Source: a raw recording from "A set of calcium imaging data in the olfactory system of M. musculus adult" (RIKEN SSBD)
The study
The authors use in vivo two-photon GCaMP imaging in adult mice to record sensory neurons, their axon terminals in olfactory bulb glomeruli, and mitral/tufted (M/T) cells, comparing activity during nasal airflow (natural breathing, artificial sniffing or continuous flow) and during odors at several dilutions.

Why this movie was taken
It is one of many trials, not chosen for what it shows. Labels indicate M/T cells (dendrites in glomeruli, inferred), odor 'Hex' (hexanoic acid or hexanal) 1:100, and continuous nasal airflow instead of sniff pulses; the odor itself may be pulsed. GCaMP variant and genotype are not given. Both panels show the same 509 x 24 µm strip, about 0.66 µm per displayed pixel. Top: fluorescence (gray, brighter with more calcium), fixed contrast, lightly smoothed. Bottom: dF/F against the mean of 47-52 s, 4 µm blur: black no change, red +30%, yellow +80%, white +150% or more, blue -25%, cyan -50%. 207 frames, 0.106 s apart, each the mean of 3 scans, cover 47.0-68.8 s of a 76 s recording. Odor onset was not recorded; about 54 s is inferred from other trials of the series. Motion and bleaching are uncorrected, so shifts or drift can mimic signal changes.

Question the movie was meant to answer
Does fluorescence in this strip change around the inferred odor time under continuous airflow, and if so where, when and in which direction?

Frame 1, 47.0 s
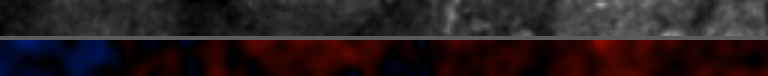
The strip most likely crosses several olfactory bulb glomeruli, where M/T cells spread their apical dendritic tufts. Sensory neurons expressing the same odorant receptor converge on each glomerulus and release glutamate onto these tufts. Depolarization then admits calcium, which GCaMP reports, while periglomerular and granule interneurons hold the output in check, so an odor can either excite or suppress a given tuft. Work in other preparations shows that sensory neurons also respond to the pressure of airflow, so sniffing normally imposes a breathing rhythm on M/T activity. Continuous flow removes the pulsed drive, and the trial asks what the odor does to calcium on that steadier background.

About 7 s before the inferred odor time, the tufts appear to be at rest with uneven ongoing activity. Broad zones of textured neuropil, probably glomeruli, are separated by dimmer gaps, and a few brighter spots and a short streak may be dendrites or small cell bodies. Calcium signal sits slightly above the baseline mean across much of the strip and somewhat below it in the neuropil at the dim end. Because this frame belongs to the baseline period, these differences probably reflect spontaneous or airflow-driven fluctuation, although noise or slight tissue motion could produce them too. A single frame cannot show whether a rhythm persists.

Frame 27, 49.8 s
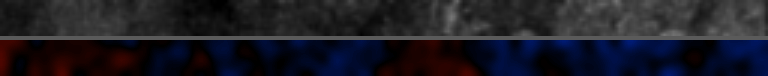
The M/T tufts remain in their resting state, with calcium wavering around baseline rather than settling at a new level. The neuropil at the dim end, below baseline at 47.0 s, rises about 7% above it by 47.6 s, falls again, and is mildly raised from 49.5 to 49.8 s. The whole opposite end slips about 6-8% below baseline at 48.2 s and recovers by 48.8 s; at 49.3 s the bright neuropil dips again by a similar amount, but the far end does not join it. The first frame's contrast between the two ends was therefore transient, not a stable difference between glomeruli.

These swings could reflect spontaneous synaptic input and local inhibition that persist under continuous airflow. However, they are weak, follow no clear shared rhythm, and form patches that do not always match the neuropil borders: at 49.8 s the raised patch spans both a dim gap and the bright streak. The landmarks do not move sideways, but noise or a slight change of focus remains possible. They set the fluctuation, roughly 5-10% for a whole zone, that any odor response must exceed.

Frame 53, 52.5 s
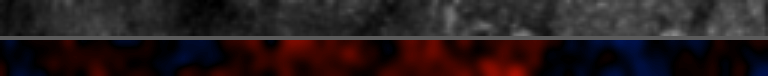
The tufts still show brief, local calcium fluctuations, but some now follow glomerular borders. At 50.1-50.2 s the bright neuropil rises by about 10%, and by about 20% in its most active part, with a clear edge against the dimmer zone beside it; it is at or below baseline by 50.3-50.5 s. At 50.7 s the dim-end neuropil dips by about 7%, again with a sharp edge. This qualifies the earlier view that patches ignore neuropil borders. Because tufts within a glomerulus share input and are electrically coupled in other preparations, a short spontaneous burst could lift them together. A brief focal shift could mimic this if neighbouring zones differ in baseline brightness.

From 52.1 s calcium rises by about 6% in the dim zone between the streak and the bright neuropil. By 52.5 s the rise, still only 6-8%, covers most of the middle of the strip and stops at the bright neuropil, which is slightly below baseline. This precedes the inferred odor time and is no larger than earlier swings, so it is probably spontaneous, though onset is uncertain. Only persistence would set it apart from the earlier transient.

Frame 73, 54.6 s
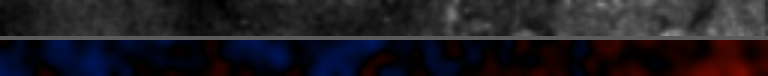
One glomerulus now fires on its own: at 53.0-53.2 s the tufts of the dim-end neuropil rise by about 12-16% on average, a rise sharply bounded where the neighbouring neuropil begins. This is the largest zone-wide change so far. A burst of shared synaptic input to one glomerulus, spontaneous or from airflow-sensitive sensory neurons, fits it better than a focal shift, because the other zones rise only about 2-7% and the bright neuropil sits slightly below baseline.

The weak rise that began at 52.1 s in the middle of the strip proves transient. It reaches the dim-end neuropil and its neighbour at 52.8 s, and by 53.2 s a low elevation covers most of the strip. By 53.6 s nearly all of it is at or slightly below baseline, apart from a dim middle patch that clears by 53.9 s. A small change of focus could contribute to this broad, low part.

Past the inferred odor time, no clear response has emerged. The bright neuropil dips at 54.3 s, then the far end rises by about 7% at 54.6 s while the dim half sits slightly low. Both changes remain within the earlier fluctuations, so excitation or suppression would have to persist to be convincing.

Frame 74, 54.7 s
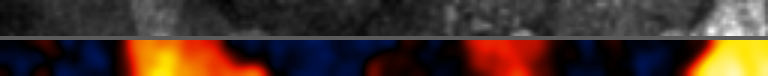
The M/T tufts of at least three separate zones are now strongly excited, most likely by the odor reaching sensory neurons whose receptors it activates. Within one frame (about 0.1 s), calcium rises by roughly 95% at the far end of the strip, by about 40-70% in a patch of the dim half, and by about 25-35% in a middle zone. Sharp edges and widths of about 45-70 µm, with the far zone cut off by the edge of the strip, fit mouse glomeruli, whose median effective diameter is about 78 µm [PMC12686850]. Tufts sharing one sensory input are therefore probably recruited together by a synchronous burst.

The tufts between these zones stay near baseline and landmark spots hold their places, so a focal shift is unlikely. The weak dips there match earlier fluctuations and do not show suppression.

The modest far-end rise at 54.6 s may have been the first sign of this response, though it was no larger than earlier swings. A dark gap separates the far-end tufts from the rest of the bright neuropil, which does not respond, so the two are probably different glomeruli. Whether the excitation lasts is still open.

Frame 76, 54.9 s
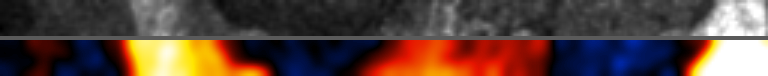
The odor-driven excitation is both growing and spreading: the tufts excited first gain more calcium, and a neighbouring group joins about 0.1 s later. The far-end tufts reach the top of the scale, at least 150% above baseline, while the patch in the dim half climbs to roughly 100-130% by 54.8 s and then levels off. Next to the first middle zone, tufts around the bright streak go from baseline to about 20% and then 40%, as the first middle zone stops rising and slips slightly. This different timing suggests a fourth glomerulus, whose sensory neurons may be less sensitive to the odor or whose input arrives later; a local interneuron delay is also possible.

The neuropil between the middle and far-end zones sits about 5% below baseline on average at 54.8 and 54.9 s, and about 10% below in its most affected part, with a sharp border at the middle zone. Interneurons driven by the active glomeruli could be inhibiting it, but the dip is still within earlier fluctuations and needs to persist.

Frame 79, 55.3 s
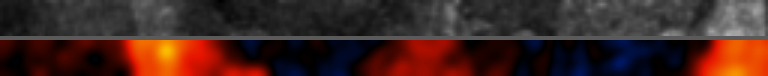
The burst of odor-driven excitation is fading within half a second of its start, as the tufts clear calcium faster than new synaptic input replaces it. The far-end tufts fall from at least 150% above baseline to about 45%. The dim-half patch holds near its peak until 55.0 s, then drops to about 50-55%. The glomeruli keep separate timing: the first middle zone is nearly back to baseline by about 55.1 s, while the tufts around the streak peak near 55.0 s and still sit at about 15-20% at 55.3 s. These differences support separate input to the two middle groups.

Such a quick fall suggests a brief volley of firing, ended by falling sensory drive or local inhibition; the true decay may be faster, since GCaMP lags calcium. The dip between the middle and far-end zones persists through 55.0 s, then shrinks to about 2% as the excitation wanes. That fits activity-driven inhibition, but it remains too small to exclude baseline fluctuation. Whether another burst follows is open.

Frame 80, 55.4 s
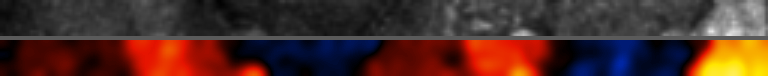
A second wave of excitation begins about 0.6 s after the first, starting in some of the same M/T tufts. Within one frame the first middle zone, almost back at baseline, jumps to about 30-45%, and the far-end tufts climb from about 45% to 70-100%. The neighbouring group around the streak keeps declining, to roughly 12%, with a sharp border between them. It also lagged in the first burst, so the two probably are separate glomeruli. The dim-half patch has not yet rejoined and is still falling, to about 35-40%.

Renewed drive soon after the first volley suggests repeated input. The odor itself may be arriving in pulses even though the airflow is continuous; a residual breathing rhythm or a local network rebound could also restart the tufts, and two bursts cannot establish a rhythm. The neuropil between the middle and far-end zones dips again, to about 5% below baseline and about 12% in its most affected part, as excitation returns. This repeated coupling strengthens the case for lateral inhibition, although the dip remains small.

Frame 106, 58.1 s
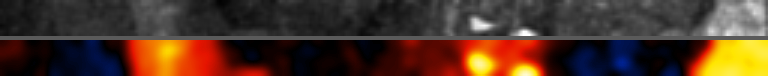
The odor response is now a regular train of bursts: the active tufts are driven again about every 0.6 s (near 1.7 Hz), so the early fall was simply the first trough. The first middle zone peaks near 55.5, 56.1, 56.65, 57.3 and 57.9 s, and the far-end tufts follow each time by about 0-0.1 s, swinging between about 40% and 130-150%. The dim-half patch peaks about 0.2 s after the middle zone in every cycle. These fixed offsets point to one shared drive that reaches each glomerulus with its own delay, not to independent drives. No such rhythm was detectable in these glomeruli before the odor, and the period matches the 0.6 s artificial sniff used in other trials of the series, so the odor itself is probably arriving in pulses.

The glomeruli also change differently from burst to burst. The middle zone grows from about 30% in the first burst to 75% by 57.9 s, while the dim-half core shrinks from about 130% to 70% and the streak group from nearly 50% to below 20%. In other work, successive odor inhalations likewise facilitate glutamate input to some glomeruli and adapt it in others [PMC8059884].

Two compact spots about 15 µm wide in the first middle zone stand out more with each burst, one already from the second, and stay bright after the surrounding tuft fades. They are probably cell bodies, perhaps external tufted cells; a thin process rises from beside one toward the tuft.

The neuropil beside the far-end zone stays about 7% below baseline, and 10-17% in its most affected part, which suggests sustained suppression that deepens slightly with each burst.

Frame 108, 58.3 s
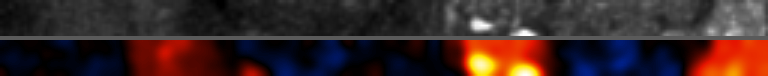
The M/T tufts begin the next cycle of the 0.6 s train, with the first middle zone again leading while the other glomeruli are still finishing the last one. In about 0.1 s the far-end tufts drop from near 90% to about 50%, then ease to about 40%, and the dim-half patch falls from 50-65% to about 20%. The patch's core and weaker flank roughly halve together, as expected if their tufts share a glomerular input that has just paused.

The first middle zone dips to about 17%, then rises to about 35-40% by 58.3 s, while the weakly raised group around the streak returns to baseline, with a sharp border between them. The opposite movements repeat the lag seen in each earlier cycle, so they reflect glomerulus-specific delays within one shared drive rather than a loss of synchrony. They also make a focal shift across the strip unlikely.

The two probable cell bodies sag to about 75-90% and then brighten again with their zone, so they probably fire anew with it. The neuropil beside the far-end zone stays about 3-5% below baseline, and about 10% in its most affected part, consistent with continuing suppression.

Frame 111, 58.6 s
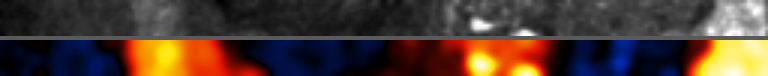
The wave of excitation that the first middle zone began now sweeps through the other responding M/T tufts, each glomerulus joining at its usual delay. The first middle zone peaks near 65% at 58.4-58.5 s and falls to about 40% by 58.6 s. The far-end tufts double to about 95% at 58.4 s, reach about 140% at 58.5 s and then ease slightly. The dim-half patch is still slipping at 58.4 s, then climbs from about 10% to nearly 80% at its core, with its flank following to about 40%.

The order is the same as in the preceding cycles, which strengthens the case for one shared drive. Differences in sensory latency could set the delays: the odor reaches threshold sooner for the more sensitive receptors, and local inhibition can hold back weakly driven tufts.

The two probable cell bodies brighten and dim with the surrounding zone, suggesting renewed firing. The neuropil beside the far-end zone stays about 5-7% below baseline, and about 10-15% in its most affected part, still consistent with suppression.

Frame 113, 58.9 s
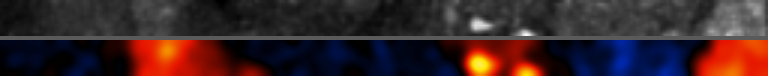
The wave of excitation that began near 58.3 s is now collapsing in every responding glomerulus, in the order in which it arrived. The first middle zone, already past its peak, drops from about 40% to 20% by about 58.7 s and then eases slightly. The far-end tufts fall from about 120% to 70% and then to about 40%. The dim-half core, last to join, holds near 70% until 58.7 s before sinking to about 45%, although its flank fades sooner. This matching order of rise and fall favours one shared drive reaching the glomeruli at staggered delays. Roughly halving per 0.1 s at the far end suggests that firing stopped abruptly, probably through a pause in sensory input or local inhibition.

The two probable cell bodies fall proportionally less, to about 80% and 60%, as expected for slower calcium clearance or continued firing. The neuropil beside the far-end zone remains about 5-7% below baseline, and about 13% in its most affected part, despite its neighbours' fall, so its suppression, if real, outlasts individual bursts; drift remains possible.

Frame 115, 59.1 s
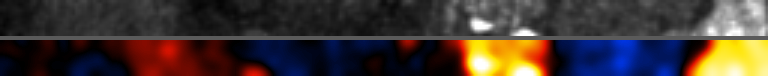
The M/T tufts launch another wave of excitation, again led by the first middle zone. In about 0.1 s its tuft jumps from roughly 15% to 50%, then reaches about 65% at 59.1 s, matching its peak in the previous wave. Both probable cell bodies rise with it to about 140-150%, which points to renewed firing rather than merely slow calcium clearance.

The far-end tufts gain little at first, then double to about 100%. The dim-half patch is still falling, to about 20%. This repeats the staggered order of earlier waves, supporting one shared drive with glomerulus-specific delays. The lead zone restarts about 0.6 s after its last rise, the same interval as between all the bursts since the first. Odor arriving in pulses would explain such regularity; breathing-linked input or a network oscillation is less likely, since no comparable rhythm was detectable in these glomeruli before the odor.

The neuropil between the two excited zones dips slightly further, to about 10% below baseline and nearly 20% in its most affected part, consistent with lateral inhibition.

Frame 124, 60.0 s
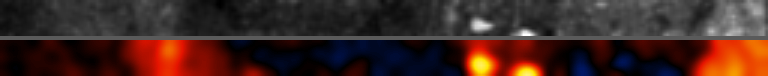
The excited M/T tufts run through two nearly identical cycles, keeping the rhythm they have followed since the response began. The first middle zone peaks near 59.1 s and again at 59.7 s (about 65-70%), each time falling to about 35% or less within about 0.2 s. The far-end tufts follow by 0.1 s, reaching about 130% in each cycle and sinking to about 30% between them. The dim-half patch lags further, its core reaching about 50% at 59.3 s and 60% at 59.8-59.9 s as the middle zone fades. The spacing is again about 0.6 s, or 1.7 Hz. Pulsed delivery of the odor is the simplest explanation, with breathing-linked input or a bulb network oscillation as alternatives. The fixed lags favour shared drive with glomerulus-specific delays.

Both probable cell bodies brighten again at about 59.6-59.7 s but stay near 70-100% between bursts, suggesting slow clearance or continued firing.

The neuropil between the excited zones dips about 13% below baseline at 59.7 s, and 20% in its most affected part, then recovers to near baseline by 60.0 s. Its suppression is therefore partly cyclic, which weakens slow drift as the explanation and fits lateral inhibition, although rhythmic motion could contribute.

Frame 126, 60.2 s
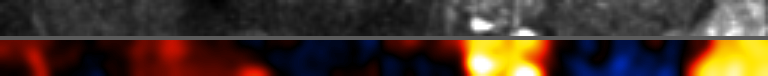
The M/T tufts begin another cycle in the expected order, and the first middle zone again responds as strongly as in any earlier burst. Its tuft climbs from about 20% to 35% in one frame, then to about 75-80% at 60.2 s, slightly above the last peak and equal to the one at 57.9 s. The rise fills the zone between sharp borders, as expected of tufts sharing one glomerular input. Both probable cell bodies brighten with it to about 145-150%, suggesting renewed firing. The far-end tufts are still falling at 60.1 s before doubling to about 90%, while the dim-half patch fades to about 15-20%. This rise, about 0.5-0.6 s after the 59.7 s peak, supports rhythmic drive with fixed lags. That the middle zone still responds this strongly late in the train, while the dim-half patch has weakened since the first burst, suggests facilitation in one glomerulus and adaptation in the other.

The neuropil between the excited zones sinks again to about 4% below baseline, and 10% in its most affected part, a weaker dip than in the cycle before.

At the dim end, a thin oblique process appears at 60.1 s and persists, about 25% up. It may be an activated dendrite, but a slight focal shift could also reveal it.

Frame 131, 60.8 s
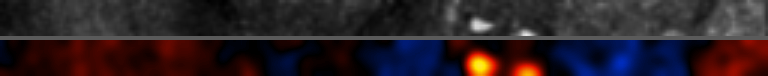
The M/T tufts complete the cycle in the usual order, then fall quieter than in any trough since the response began. The first middle zone fades from its peak, roughly halving with each 0.1 s from 60.5 s and nearing baseline by 60.8 s. The far-end tufts peak at about 135% near 60.3-60.4 s, and the dim-half core at about 50% at 60.4-60.5 s; both sink to about 10%. The preserved lags fit shared drive with glomerulus-specific delays. A restart was due by about 60.8 s and none is seen, which suggests a delayed cycle or the end or waning of the odor drive. Ten bursts have now followed the response onset.

Both probable cell bodies hold near 125-150% until 60.4 s, then decline to about 50-75% while the surrounding tuft is nearly silent, favouring slow calcium clearance.

The neuropil beside the far-end zone stays about 3-7% below baseline, and 10-13% in its most affected part, despite the lull, unlike its recovery at 60.0 s. Strictly cycle-locked inhibition is therefore less convincing; lasting suppression or drift may contribute. The tufts around the streak also slip about 6% below baseline. The oblique process fades by about 60.5 s, leaving transient activation or a focal shift possible.

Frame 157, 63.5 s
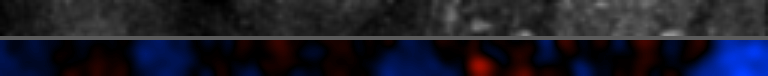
The M/T tufts have stopped bursting, and the far-end glomerulus swings from excitation to suppression. Its tufts fall from about 12% above baseline to about 20% below it by 61.2 s, reach about 25% below near 62 s, and are still about 20% below at 63.5 s. No middle-zone or dim-half wave follows, which suggests that the odor, or its train of pulses, has ended; offset was not recorded. The undershoot stops sharply at the dark gap and landmark spots hold their places, so a focal shift is unlikely. Dropping below baseline implies that these tufts had ongoing calcium activity, now probably silenced by lingering local inhibition, intrinsic hyperpolarization or reduced sensory drive. In other mice, glomeruli excited by an odor likewise tend to show an inverted response for seconds after it ends [PMC13066794]. The streak group undershoots too, but only by about 5-9%.

Both probable cell bodies decline over about 2.5 s to roughly 10-20%, with only weak calcium in the surrounding tuft, again favouring slow clearance.

The neuropil between the middle and far-end zones returns to baseline at 61.0 s as bursting stops, slips to about 8% below at 61.7-61.8 s, and is near baseline by 63.5 s, which fits activity-driven inhibition better than steady drift. The dim-end glomerulus rises by about 13% at 60.9-61.2 s on its own, much like its spontaneous event at 53.1 s.

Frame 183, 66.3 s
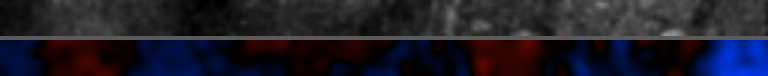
The responding glomeruli remain out of the odor-driven state, while the far-end tufts stay suppressed and the first middle zone shows only small, isolated events. The far-end tufts hold about 15-20% below baseline, easing to about 12% at 65.5 s, so their undershoot has now lasted about 5 s and is slowly shrinking. Uniform bleaching would not stop at a glomerular border, which favours prolonged inhibition, intrinsic hyperpolarization or loss of tonic sensory drive.

The first middle zone rises to about 25% by 64.5 s, with two compact spots at its edge near 45-50%, falls to baseline level, reaches about 12% at 65.6 s and is near 7% at 66.3 s. Those spots lie directly above the two probable cell bodies, which themselves stay below 25%, so they may be dendrites in the tuft that receive input without driving much somatic firing. The dim-end neuropil rises about 17% at 64.4 s and about 10% at 65.3 s, falling back between. Without a far-end partner, these weak events resemble spontaneous or airflow-driven input more than renewed odor drive.

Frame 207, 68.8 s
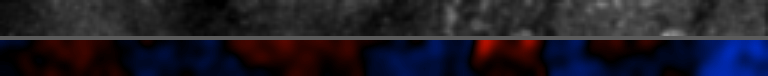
The far-end M/T tufts stay suppressed, but their inhibition or loss of drive now seems to be loosening. Calcium there eases from about 18% below baseline at 66.7 s to about 10% below from 66.8 s, slips to about 17% below near 67.9 s, reaches about 7% below at 68.4 s, and is about 14% below at 68.8 s. The undershoot has therefore lasted more than 7 s without full recovery, far longer than a pause between bursts. Its slow, uneven recovery suggests tonic input that waxes and wanes rather than a fixed loss of signal, though slow focal drift cannot be fully excluded.

The other glomeruli show only brief, weak activity. The dim-end neuropil rises about 8% at 66.7 s and 12-20% from 68.2 to 68.6 s, its largest event of the movie, and the first middle zone, near baseline at 68.4 s, reaches about 10% at 68.8 s, with two spots at its edge near 20%, at the same places as at 64.5 s. These rises are not shared across glomeruli, so they probably reflect spontaneous or airflow-driven input, not renewed odor bursting.

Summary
M/T cells spread their apical tufts in glomeruli, where sensory neurons excite them and interneurons restrain them; GCaMP reports the resulting calcium. From 47 to 54.6 s the tufts showed only weak, brief fluctuations, including one event confined to the dim-end glomerulus at 53.1 s. At 54.7 s tufts in at least three probable glomeruli were strongly excited together, and a fourth group around the streak followed about 0.1 s later. The far-end tufts reached at least 150% above baseline.

The response then came as ten bursts, one every 0.6 s, until about 60.5 s. From the second burst the middle zone led, the far end followed by about 0.1 s and the dim half by about 0.2 s, as expected from one shared drive with glomerulus-specific delays. The middle zone grew from about 30% to over 70%, while the dim half and streak group shrank to less than half of their first peaks. Neuropil between active zones sat about 6% below baseline throughout. After 61 s bursting stopped, and the far-end tufts fell 20-25% below baseline, recovering only partly, to about 10-15% below, by 68.8 s.

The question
Yes: fluorescence changes soon after the inferred odor time, mainly upward and in discrete zones. Excitation of several probable glomeruli is clear at 54.7-54.9 s and repeats in every cycle to 60.5 s. The intervening neuropil falls by about 6% on average and up to 20% in its most affected part. That is small against its baseline swings, but it lasts as long as the bursts do, and the three other trials of this odor and strip examined show the same decrease, so odor-linked suppression is likely. The far-end undershoot from about 61.1 s is the stronger decrease: it stops at a tissue border, persists at 68.8 s and also recurs in those trials. The movie thus answers where, when and in which direction, clearly for excitation and, with its replicates, fairly well for suppression. Attribution to odor still rests on an inferred onset and no blank trial.

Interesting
1. Bursts repeat at 1.66 Hz with fixed lags despite continuous airflow. The rate equals that of the artificial sniffs in the periodic trials, is absent from the responding glomeruli before and after the odor, and recurs in the second continuous-flow trial. Odor arriving in pulses is therefore the likeliest cause, ahead of breathing or a network rhythm. I am very confident of the rhythm and fairly confident of its source. The valve record, or a photoionization trace of odor at the nose with respiration, would settle it.

2. Under one shared drive, one glomerulus facilitates while two adapt. Other work finds the same mix in glutamate input across inhalations, including slow facilitation to hexanoic acid [PMC8059884], so sensory input may set it. The two probable cell bodies in the facilitating zone grow with it and fade over seconds after the last burst; they may be external tufted cells. Confidence is high for the trends and low to moderate for cause and identity. Imaging sensory terminals and cell-type labelling would test both.

3. The far-end tufts, among the most strongly excited, then stay below baseline for more than 7 s. Prolonged inhibition, intrinsic hyperpolarization or loss of tonic sensory drive could explain this; post-odor responses of inverted sign lasting seconds are known in mouse glomeruli [PMC13066794]. Confidence is high that it happens and low as to why. Terminal imaging and local GABA-receptor block would separate the causes.

